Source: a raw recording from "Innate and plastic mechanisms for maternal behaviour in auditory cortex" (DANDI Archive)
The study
Mouse pups away from the nest emit ultrasonic distress calls, and virgin females can come to retrieve them while co-housed with a mother and litter. The authors imaged excitatory or inhibitory neurons in the auditory cortex of female mice during tones, pup calls and calls morphed faster or slower, asking how much call sensitivity is innate and how experience and oxytocin shape it.

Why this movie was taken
It is one of many recordings, from a series on one C57BL/6 virgin tested for retrieval every 12 h and imaged from baseline through co-housing; this session is 24 h after first retrieval. Prototypical calls (commonest interval between syllables; session label 71b, j6a, 61f) were played, but sound times are not stored. The single grey panel is in vivo two-photon imaging of a calcium indicator (type not recorded) in excitatory neurons; cells brighten as calcium rises with firing. Raw frames 976-1209 of 1220, at 3.9 Hz (0.256 s per frame), give 58.62 s. A running mean of 5 frames (1.3 s) and 1.1 px smoothing blur fast events; fine flicker is photon noise. Contrast is fixed; motion and bleaching are uncorrected. Scale and orientation are unknown. The excerpt was not chosen for its content and may be uneventful.

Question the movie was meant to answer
Do excitatory neurons in this field change brightness while prototypical pup calls are played, and if so which ones and when?

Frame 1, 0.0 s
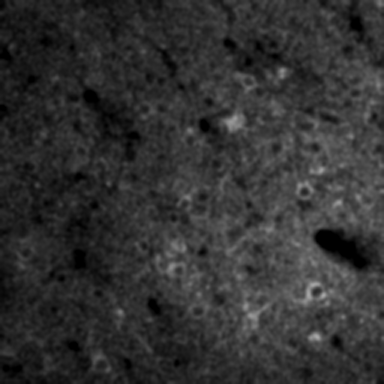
The tissue is a living layer of auditory cortex, where excitatory neurons turn sound-driven input into spikes. Each spike lets calcium in through voltage-gated channels, and the indicator brightens, typically within a fraction of a second, then fades over a second or so. Excitatory cells normally answer sound sparsely, because local inhibition limits how many fire. The experiment asks which of these cells respond to prototypical pup calls in a virgin that began retrieving a day ago. Without stored sound times, a brightening can show activity but cannot be tied to a call.

At this moment most of the population appears to be at resting calcium. A few cell bodies show as rings, the indicator filling the cytoplasm but sparing the nucleus. The clearest are one beside the large vessel and another on its opposite side. Fine processes and a diffuse haze of dendrites and axons fill the space between them. The vessels are dark because plasma and blood cells lack indicator. One filled, irregular bright body next to a small vessel could be an active cell, or one with high expression or a loaded nucleus. A single frame cannot separate steady brightness from firing, so later changes must decide.

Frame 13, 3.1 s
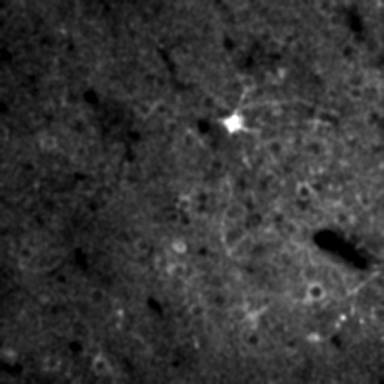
The filled cell beside the small vessel has just fired, probably in a burst. Its body changes little until 2.6 s, then at least doubles to the display ceiling by 3.1 s, and the dendrites radiating from it light up too. A long, thin process farther away appears with them and is probably another of its branches, though no link is visible. Spikes starting near the soma probably travel back into these branches and open their voltage-gated calcium channels. This settles the earlier doubt about whether the cell is active, though its filled look at rest still suggests high expression or indicator in the nucleus.

The activity is sparse: the ring-shaped cells near the large vessel stay close to their starting brightness. A few puncta and the start of a thin process below that vessel also brighten, perhaps dendrites or axons of other active neurons. The tissue slides sideways slightly around 1.5 s, but it is back by 2.3 s and the vessels keep their outlines, so motion is a poor explanation for the jump. A call may have driven it, but spontaneous firing is equally possible.

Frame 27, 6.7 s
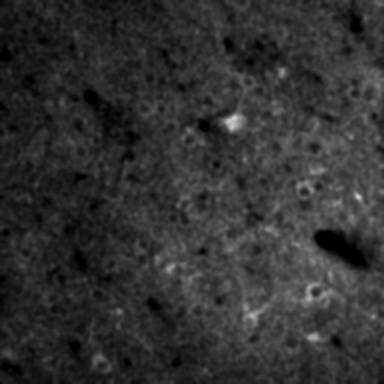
The filled cell is clearing calcium after its burst. Its dendrites fade first, mostly by 4.9 s, while the soma stays intense until about 5.4 s, then dims clearly by 6.7 s. Thin branches have more membrane per volume, so pumps can clear their calcium faster than the soma's. The soma looks blunter as its light falls, but the vessels keep their outlines, so motion need not be invoked.

Near the large vessel, other neurites follow the filled cell in sequence. A forked process beside the vessel's end, with puncta below it, is strongest around 3.6 to 3.8 s and is largely gone by 5 s. Two compact spots, one on each side of the vessel, start rising about 3.8 to 4.1 s, peak near 5 s and weaken by 6.1 to 6.7 s. Because the fork peaks over a second before the spots, they are probably separate elements, such as dendrites of other active neurons cut by the imaging plane. The ring cells show no clear response, so activity remains sparse.

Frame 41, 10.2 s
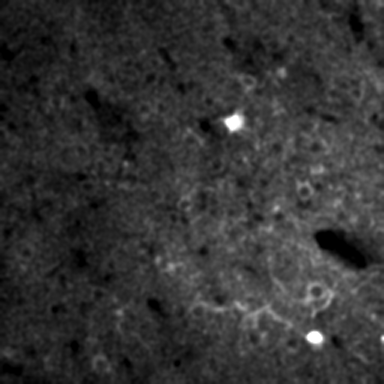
A second neuron has joined the activity: the compact body below the large vessel stays dim through 9.0 s, then at least doubles to the display ceiling by 9.7 s. Branches converging on it light up at the same time, one set running away from the vessel and another curving past the ring-shaped cell, so spikes are probably invading its dendrites. The adjacent ring cell barely changes and the vessels keep their outlines, which argues for calcium entry rather than motion.

The filled cell bottoms out near 7.4 s and surges again by 8.4 to 9.0 s, and its processes again fade before its soma. This repeat strengthens the case for real bursts. The second neuron starts rising about one and a half seconds after the filled cell, so they need not share one trigger. A small spot at the field's edge brightens with the second neuron. The fork and spots near the large vessel stay quiet this time, so they do not follow every burst of the filled cell. Calls could be driving any of these cells, but most remain quiet.

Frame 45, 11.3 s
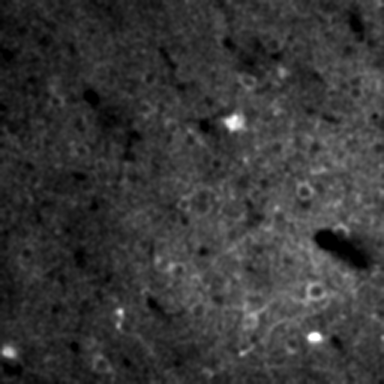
Several more cells and neurites have become active within about a second of the second neuron's burst. Between 10.5 and 11.3 s a ring-shaped cell appears against the large vessel, a compact body next to a vessel at the field's far edge lights up, and a pair of puncta brightens. A thin process running from below the ring cell toward a bright tip strengthens with them. The vessels keep their outlines over this second, so shared calcium entry explains these changes better than a slip in depth, though a very small slip cannot be excluded.

The branches around the second neuron meanwhile fade, as thin dendrites would when they clear calcium ahead of the soma. This supports the earlier reading that spikes had invaded them. The second neuron's soma stays intense, consistent with slow clearance or continued firing. The filled cell dims, showing a more irregular outline. Near-simultaneous activity in separate cells could reflect shared input, from a call or from a change in the animal's internal state, but without sound times this is a guess.

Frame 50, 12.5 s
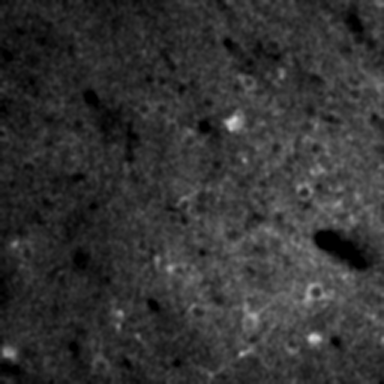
The active neurons are probably clearing calcium with little or no new firing. The second neuron stays intense through 11.5 s, then loses brightness steadily to a dull body by 12.5 s, while the filled cell fades more gradually. The edge body and the pair of puncta peak near 11.8 to 12.0 s and then decline. Such a fall fits pumps and exchangers removing calcium as the indicator releases it. The ring-shaped cell between the large vessel and the second neuron loses little, so a uniform loss of focus is a poor explanation.

The ring against the large vessel fades from 11.8 s, in step with the edge body and the puncta. It had appeared with them too, so it is more likely a neuron that fired briefly than a cell drifting through focus. The pale soma nearby and the process reaching toward the ring-shaped cell brighten slightly at about 11.5 to 11.8 s, then fade, which may be weak activity. The tissue slides sideways slightly near 12.3 s, after these declines have begun. The shared decline could follow a common pause in drive, but without sound times that is only a guess.

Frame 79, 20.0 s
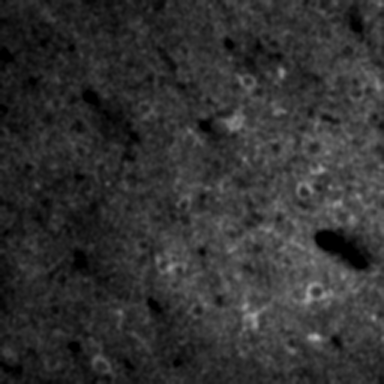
Dendrites are now producing the clearest events, while the active cell bodies settle toward rest. From about 13.1 s a branched arbor lights up on the far side of the small vessel from the filled cell; it peaks at 13.8 s and is gone by 15.1 s. Because the nearby ring-shaped cells hold steady, brief calcium entry is likelier than a focus shift. No soma is visibly attached, so these branches probably belong to a neuron outside the plane, with back-propagating or local dendritic spikes opening their channels. One branch stops near the small vessel, but the filled cell does not surge with it, so ownership is uncertain.

Beyond the large vessel, the forked process that lit up at 3.6 s brightens again, more weakly, from about 16 s, peaks at 16.9 s and is mostly gone by 18.2 s. A second curving process brightens near it. Neither the filled cell nor the two spots beside the vessel surge with the fork, so the fork can be recruited without them.

The filled cell has lost most of its excess brightness by about 15 s, then drifts slightly lower, consistent with the end of clearance. The second neuron fades too, and the edge body almost disappears. The pale soma near the second neuron remains visible with its process.

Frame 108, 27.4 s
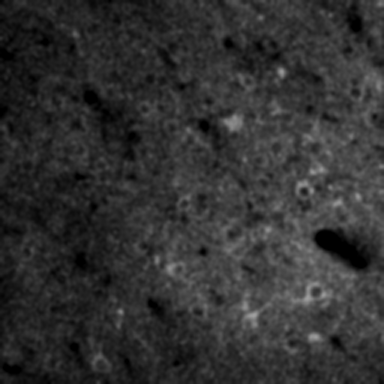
The imaged population is now mostly quiet, with calcium near rest in every cell body that can be followed. The filled cell and the second neuron neither surge nor fall much further, so their earlier bursts have probably ended and what remains is largely baseline indicator. If calls were playing, they evoked no obvious somatic response here, though weak or single-spike responses could be lost in the averaging.

The few changes are in fine processes. An arching process near the large vessel is faintly visible at 21.2 to 22.5 s, then breaks up. A short segment near the second neuron brightens at 23.6 to 24.6 s, close to where the thin process and its bright tip lit up at 11.3 s. The vessels are especially steady then, so brief calcium entry into the same neurite is likelier than a depth shift. A punctum beside a ring-shaped cell brightens for about a second, from 25.1 to 26.4 s, as a small neurite would after brief firing or input. The pale soma and its process remain visible, which favours a resting neuron with a basally visible dendrite.

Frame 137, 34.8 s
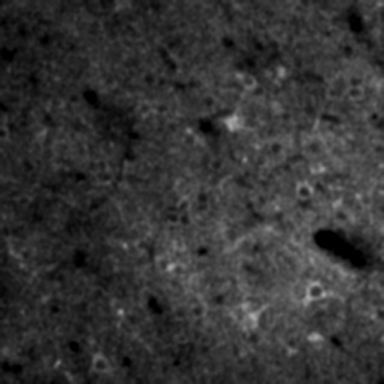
A dendritic branch has fired briefly while most cell bodies stay near resting calcium. The forked, beaded process beside the far end of the large vessel starts to rise at 28.7 to 28.9 s, peaks at 29.7 s and is gone by 31.2 s. It is the same fork that lit up at 3.6 and 16.9 s. The nearby ring-shaped cell and the second neuron hold steady, so calcium entry is likelier than a depth shift. No parent soma is visible, so back-propagating spikes and a local dendritic spike both remain possible. The filled cell rises modestly at the same moment, by roughly a quarter on screen, which permits but does not show a shared drive. The spots beside the vessel do not surge, so they behave separately from the fork.

The pale soma and a spot touching it brighten from 32.0 s, peak near 33 s, then fade by 34.8 s. This is probably a small response, so my view of that neuron as simply resting is less secure.

By 34.8 s the filled cell is again slightly brighter, with a thin process, probably its dendrite, leading from it. The large vessels keep their outlines, so weak firing is at least as likely as a small change of focus.

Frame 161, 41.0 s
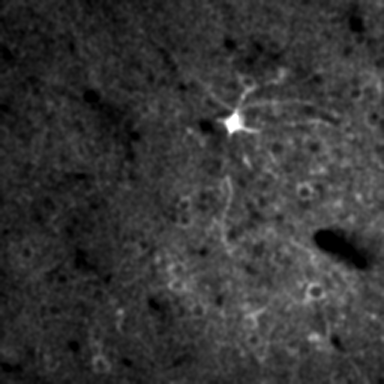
The filled cell has fired again, probably in a strong burst, after about 30 s without a clear surge. It is slightly brighter until about 36 s, dims by 36.9 s as the tissue slides briefly sideways, and is still dull at 39.9 s. By 41.0 s the soma has at least doubled to the display ceiling and several dendrites light up with it. Two long branches run away from the small vessel, and a thicker one passes the nearby ring-shaped cell. Spikes travelling back from the soma would open calcium channels in all of them at once.

The sideways slip at 36.9 s is the largest so far, yet it produced no surge, while at 41.0 s the vessels are nearly still and the ring-shaped cells barely change. Motion is therefore a poor explanation for the burst.

A long, hooked process farther from the soma lights up too, with no visible link. It is the thin process that appeared with the burst at 3.1 s, so it is probably a branch of this cell that leaves and re-enters the plane. The second neuron stays quiet, so the somatic response remains sparse. Whether a call triggered it is unknown.

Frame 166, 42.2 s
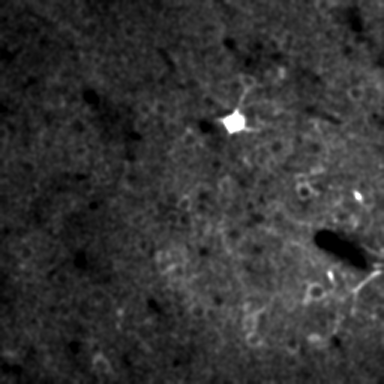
A second set of neurites, and a second cell body, have become active within about a second of the filled cell's burst. Near the far end of the large vessel, the forked process appears at 41.2 to 41.5 s and strengthens through 42.2 s. Two compact spots, one on each side of the vessel, start at about 41.5 s. The ring-shaped cells there barely brighten, so calcium entry is the better explanation. The fork and spots also followed the filled cell's surge at 3.1 s, which hints at shared input. But the fork lit up without the spots at 16.9 and 29.7 s, so they are probably separate elements.

Directly beneath the pale soma, a ring-shaped neuron brightens from 41.0 s, peaks at 41.7 to 42.0 s and is fading by 42.2 s. Its nucleus stays dark, and the same dark nucleus was visible there earlier, so this is a neuron in the plane that has probably fired rather than a cell brought into focus.

The filled cell's soma stays intense while most of its dendrites fade by 42.2 s, as in its first burst. The hooked process fades with them, which fits one neuron. The second neuron remains quiet.

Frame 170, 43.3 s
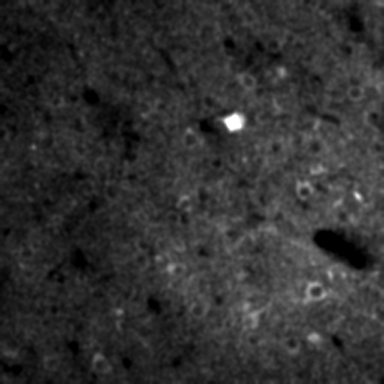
Calcium is now being cleared from the neurites near the large vessel, with no sign of a further burst there. The forked process holds until about 42.5 s, then thins and is nearly gone by 43.3 s. The compact spot on its side of the vessel fades over the same second, while the spot on the other side is still bright, though smaller. The matching decline does not mean that the fork and nearer spot share a neuron, because the fork has lit up without either spot before. The farther spot may be a thicker branch, with slower clearance. The 1.3 s averaging means the real decay could be quicker.

The filled cell loses its last visible branches by 42.7 s, but its soma shrinks only slightly and is clipped at full brightness, so its slower decline is partly hidden. The ring-shaped neuron beneath the pale soma returns to near rest by 43.3 s, completing a brief transient of about two seconds. The vessels and the ring beside the large vessel hold steady, so clearance explains the dendritic loss better than a depth shift. No other soma joins in.

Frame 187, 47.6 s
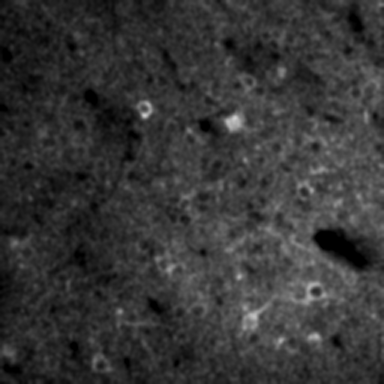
A ring-shaped neuron has joined the activity on the other side of the small vessel from the filled cell. It stays near rest until 47.4 s, then more than doubles by 47.6 s. Its nucleus stays dark, so the calcium signal comes from indicator in the cytoplasm around it. Only a faint ring was discernible there around 45.6 to 46.1 s, and neighbouring rings do not jump with it, which favours new firing over motion. Whether a call drove it is unknown.

The filled cell meanwhile dims, but not steadily: a small second rise from 44.5 to 45.3 s interrupts the fall before it becomes a dull body by 46.6 s. With the tissue still at that moment, this is probably residual firing on top of slow clearance from a large load, perhaps including its nucleus.

The pale soma and its process brighten from 46.6 s and peak near 47.1 to 47.6 s, more strongly than at 33 s, so this neuron has probably responded again. A distant capillary lengthens and another thin process appears then, so a slight change of depth may contribute. The last spot beyond the large vessel is gone by 44.8 s.

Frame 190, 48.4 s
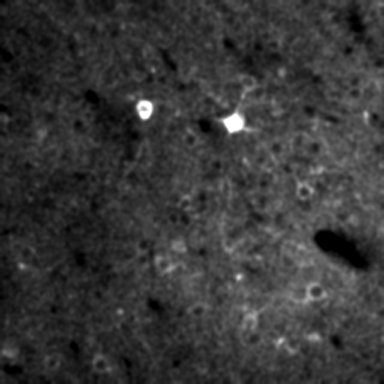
Two excitatory neurons are now active almost together, the closest overlap of strong somatic responses so far. The ring-shaped neuron leads slightly: it keeps brightening from 47.6 s until much of its rim is saturated by 48.4 s, with a faint short process beside it, which strengthens the case for sustained firing. Its dark centre narrows, probably because light from the bright surrounding cytoplasm spills into it rather than because the nucleus itself has filled with calcium signal.

The filled cell follows within about 0.3 s, rising at 47.9 s and then abruptly by 48.1 s. Its dendrites light up with it, including one running toward the neighbouring ring-shaped cell, as in its earlier bursts. Such a short lag is compatible with shared input, but does not prove it.

Other elements join in: a short process and a punctum between the pale soma and the second neuron brighten at 47.6 to 48.4 s, and a ring-shaped cell beside the large vessel rises by about a sixth. The pale soma and its process fade from their own small response. The vessels move little while the two somata surge, so motion cannot easily explain this broader activation.

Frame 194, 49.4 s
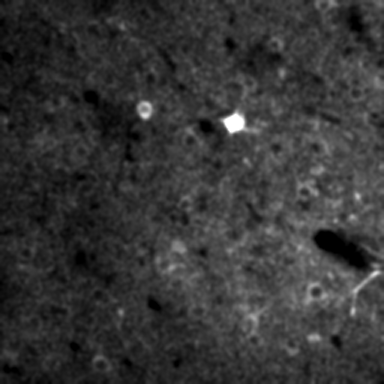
The forked dendrite near the far end of the large vessel has become active again, the same one seen at 29.7 and 42.2 s. It begins at 48.6 s, then strengthens through 49.4 s along its bent shaft to a bright tip, and a fainter strand appears across the vessel. The adjacent ring-shaped cell stays steady, favouring calcium entry. As at 41 s, it follows the filled cell's surge by roughly half a second to a second. But the fork also fired at 16.9 s without a filled-cell surge, so any shared input is not exclusive, and its soma is out of view.

The ring-shaped neuron has probably stopped firing: its rim dims sharply after 48.9 s and its dark nucleus reopens, supporting spilled light as the reason the centre had narrowed. The filled cell's soma stays saturated while its branch toward the neighbouring ring-shaped cell holds to 49.1 s, then disappears, as thin branches did in its earlier bursts. The puncta that lit up at 48.4 s fade as well. The tissue slides sideways briefly and slightly near 49.2 s, perhaps with a small movement of the animal, but the vessels largely keep their outlines, so calcium clearance is the main explanation.

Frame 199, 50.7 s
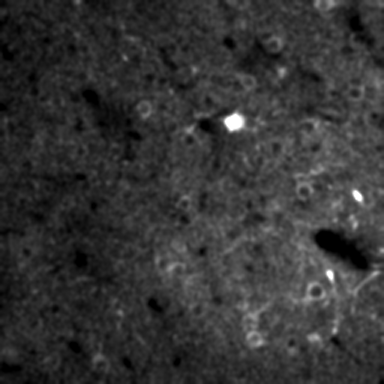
Calcium is rising in two more neurites beside the large vessel as the forked dendrite clears. The compact spot beyond the vessel brightens from 49.4 s, and the one on the fork's side rises with it or just after; both are intense by 50.2 s. A thin, beaded process then becomes visible running from the nearer spot, so this spot is probably a thick dendrite crossing the plane. The fork fades from about 50.2 s, so it again peaks before the spots, as at 3.8 and 42.2 s, which fits separate elements recruited in a repeated order.

The ring-shaped neuron beneath the pale soma fires again: its rim rises from 49.4 s and is bright by 50.2 to 50.7 s, as it was at 41.7 s. The pale soma and its process remain visible beside it, so these are two cells, not one cut at two depths. The steady ring cell beside the nearer spot also favours calcium entry over motion.

The first ring-shaped neuron has lost nearly nine tenths of its excess brightness by 50.7 s, consistent with clearance after firing stops. The filled cell's soma remains saturated, hiding any decline, while the second neuron stays quiet.

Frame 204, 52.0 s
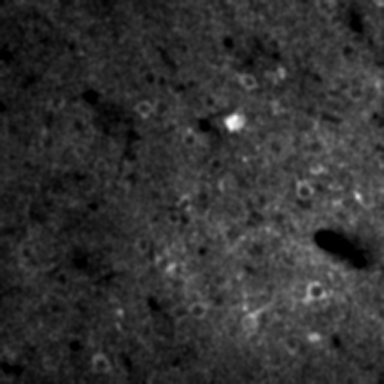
The active cells are now clearing calcium, with no new burst in view. Beside the large vessel, the forked dendrite is lost by about 51.5 s. The spot on its side dims sharply from 51.2 s and is nearly gone by 52.0 s. The spot across the vessel stays intense until about 51.2 s, then shrinks to a small point. The nearer spot also faded first at 43.3 s, so the order probably reflects a lasting difference, such as a thicker far branch with slower clearance, or separate neurons.

The filled cell's soma finally drops below saturation, unevenly from 51.5 s, over three seconds after its surge. Its calcium load was probably large, or some firing continued.

The ring-shaped neuron beneath the pale soma fades from 50.9 s to near rest by 52.0 s, leaving its dark nucleus, while the pale soma and its process stay in view. The ring fades over the same second as the spots, and the vessels and the ring cell beside the nearer spot hold steady, so clearance explains the loss better than a depth shift.

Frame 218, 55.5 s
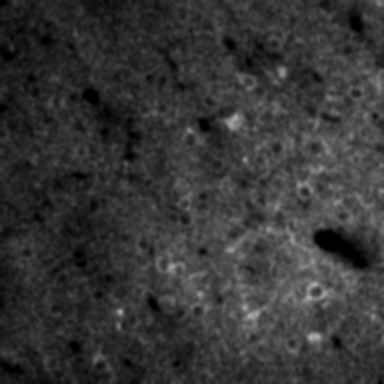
The active neurons are finishing their calcium clearance, and no soma starts a new strong burst. The filled cell loses most of its excess brightness between 52.0 and 53.8 s, then holds as a dull body that tapers toward the small vessel. A fall that is fast at first and then levels off fits pumps and exchangers bringing calcium down once firing stops. The last spot beyond the large vessel fades to background by about 53.8 s.

Meanwhile an arching process beside the large vessel, probably the one seen at 21 s, strengthens gradually from about 54.3 s, together with the haze of neurites around it. A thin strand near the vessel's end is distinct by 55.0 s, and the pair of puncta that lit up at 11.3 s brightens again, more weakly, by 55.5 s. This slow, spread-out rise is unlike the abrupt dendritic events earlier. It could be weak calcium entry shared by many fine processes, or a small change of focus; the vessels move little, so neither can be excluded. The ring-shaped cells nearest the large vessel show no distinct response of their own.

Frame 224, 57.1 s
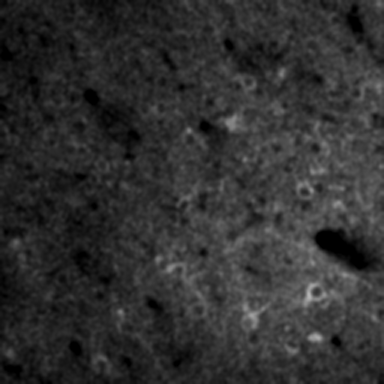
The imaged neurons are mostly settling back to rest. The arching process holds until about 56.6 s, then fades to a trace by 57.1 s. The haze around it and the pair of puncta fall over the same period, which fits the end of a weak, shared rise in fine processes. The tissue also slides slightly sideways from about 56.8 s as a nearby capillary profile lengthens, so motion probably contributes to the timing.

The filled cell's soma dims and blurs further as the tissue moves, so clearance and defocus cannot be separated. The second neuron and the ring cell beside the large vessel hold steady, showing no new firing.

The pale soma shows a ring beneath its process, as it has at other quiet moments, and brightens only slightly. The ring-shaped neuron below it, active at 41.7 and 50.2 s, is at rest.

A small spot at the edge opposite the large vessel brightens around 56.6 s and weakens by 57.1 s. The same spot brightened at about 12.5 and 47.6 s, so this is probably brief calcium entry in a neurite that is repeatedly active.

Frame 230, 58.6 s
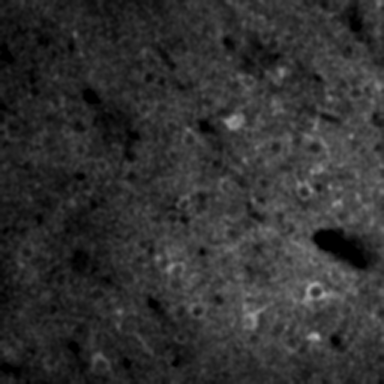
The imaged neurons end the recording without a clear new burst, as the tissue settles back from a slight sideways shift. Between 57.6 and 58.1 s a thin process along the large vessel and the last of the arch fade, as dark round profiles, probably unlabelled nuclei or capillaries in cross-section, become distinct elsewhere.

The filled cell becomes rounder, sharper and slightly brighter from 58.1 s, but none of its dendrites light up, unlike in its bursts. Refocusing is therefore likelier than firing, and its dimming before 57.1 s was probably partly defocus. The ring cell beside the large vessel and the second neuron stay near their previous brightness.

Across the excerpt, the filled cell, the second neuron and the ring-shaped neuron beyond the small vessel gave the strongest somatic responses. A ring-shaped neuron beneath the pale soma fired more weakly twice, several dendrites lit up, and most cells stayed quiet. The responses were sparse but bunched in time, as shared input would produce. Without sound times none of it can be assigned to pup calls.

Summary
Excitatory neurons in auditory cortex turn synaptic drive into spikes. Each spike admits calcium, which brightens the indicator until pumps and exchangers clear it. Here, activity was sparse but bunched in time. The filled cell beside the small vessel surged at about 3.1, 8.4-9.0, 41.0 and 48.1 s, with dendrites that usually faded before its soma. The second neuron, below the large vessel, brightened at 9.7 s and dimmed by 12.5 s. A ring-shaped neuron beyond the small vessel rose at 47.6-48.4 s and was near rest by about 52 s. Another, beneath the pale soma, brightened at 41.7 and 50.2 s. A ring against the large vessel and a body at the field's edge lit up together at 11-12 s. A branched arbor without a visible soma lit up at 13.8 s, and one forked dendrite at about 3.8, 16.9, 29.7, 42.2 and 49.7 s, through back-propagating or local spikes. Most other cell bodies stayed quiet, especially at 20-28 s and after 53.8 s. The tissue slid sideways only slightly and the vessels largely kept their outlines, so drift is a poor explanation for the large events, though small changes remain uncertain.

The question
Partly. Some excitatory neurons do change brightness: the filled cell (3.1, 8.4-9.0, 41.0, 48.1 s), the second neuron (9.7 s), one ring-shaped neuron (47.6-48.4 s) and a weaker one beneath the pale soma (41.7, 50.2 s), plus several dendrites. The frames at 42.2 and 49.4 s show clear activity, with steady vessels and ring cells nearby arguing against motion; those at 0.0 and 58.6 s show the quieter state. Whether pup calls drove these changes is not answered, because sound times are missing and spontaneous firing looks the same. The events showed no reliable fixed period that could stand in for a stimulus schedule. Averaging over 1.3 s also blurs onsets and could hide weak responses, so quiet cells cannot be called unresponsive. One session cannot show an effect of experience.

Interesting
1. Separate cells and neurites tended to brighten together, near 3-4, 10.5-12, 41-42 and 47-50 s. Onsets at 17 active sites, chosen because they were active, fell within a second of one another about twice as often as when each site's timing was shuffled. Shared input, from calls or from a change of state, would do this; my confidence in the clustering is moderate and in its cause low. Slight sideways tissue shifts accompanied some of these moments, and in other mice brief whisker and body twitches modulated about 6% of excitatory neurons in auditory cortex (PMC13326863). But the largest shift, at 36.9 s, came with no burst. Sound times and a video of the animal would separate these causes.

2. The forked dendrite lit up five times, three of them within about a second of a filled-cell surge, but it stayed silent after 8.4 s and fired at 16.9 s without one. The spots beside the large vessel brightened only with the three surges at 3.1, 41.0 and 48.1 s, and peaked after the fork each time. I am fairly sure that fork and spots are separate elements and of calcium entry, but not of its source. Fast volumetric imaging of the parent somata would distinguish back-propagating from local dendritic spikes.

3. The filled cell fired the most strong bursts of any soma and looked filled even at rest, while the ring-shaped neurons kept a dark nucleus when active. High expression, with indicator in the nucleus, could alter calcium buffering and slow its decay, or the cell could be a distinct, more excitable type. Sparse bursting cells, about 5% of superficial neurons, are also described in auditory cortex after training on a sound (PMC7459331). My confidence is low. A nuclear marker, cell-type staining and simultaneous electrical recording would help decide.

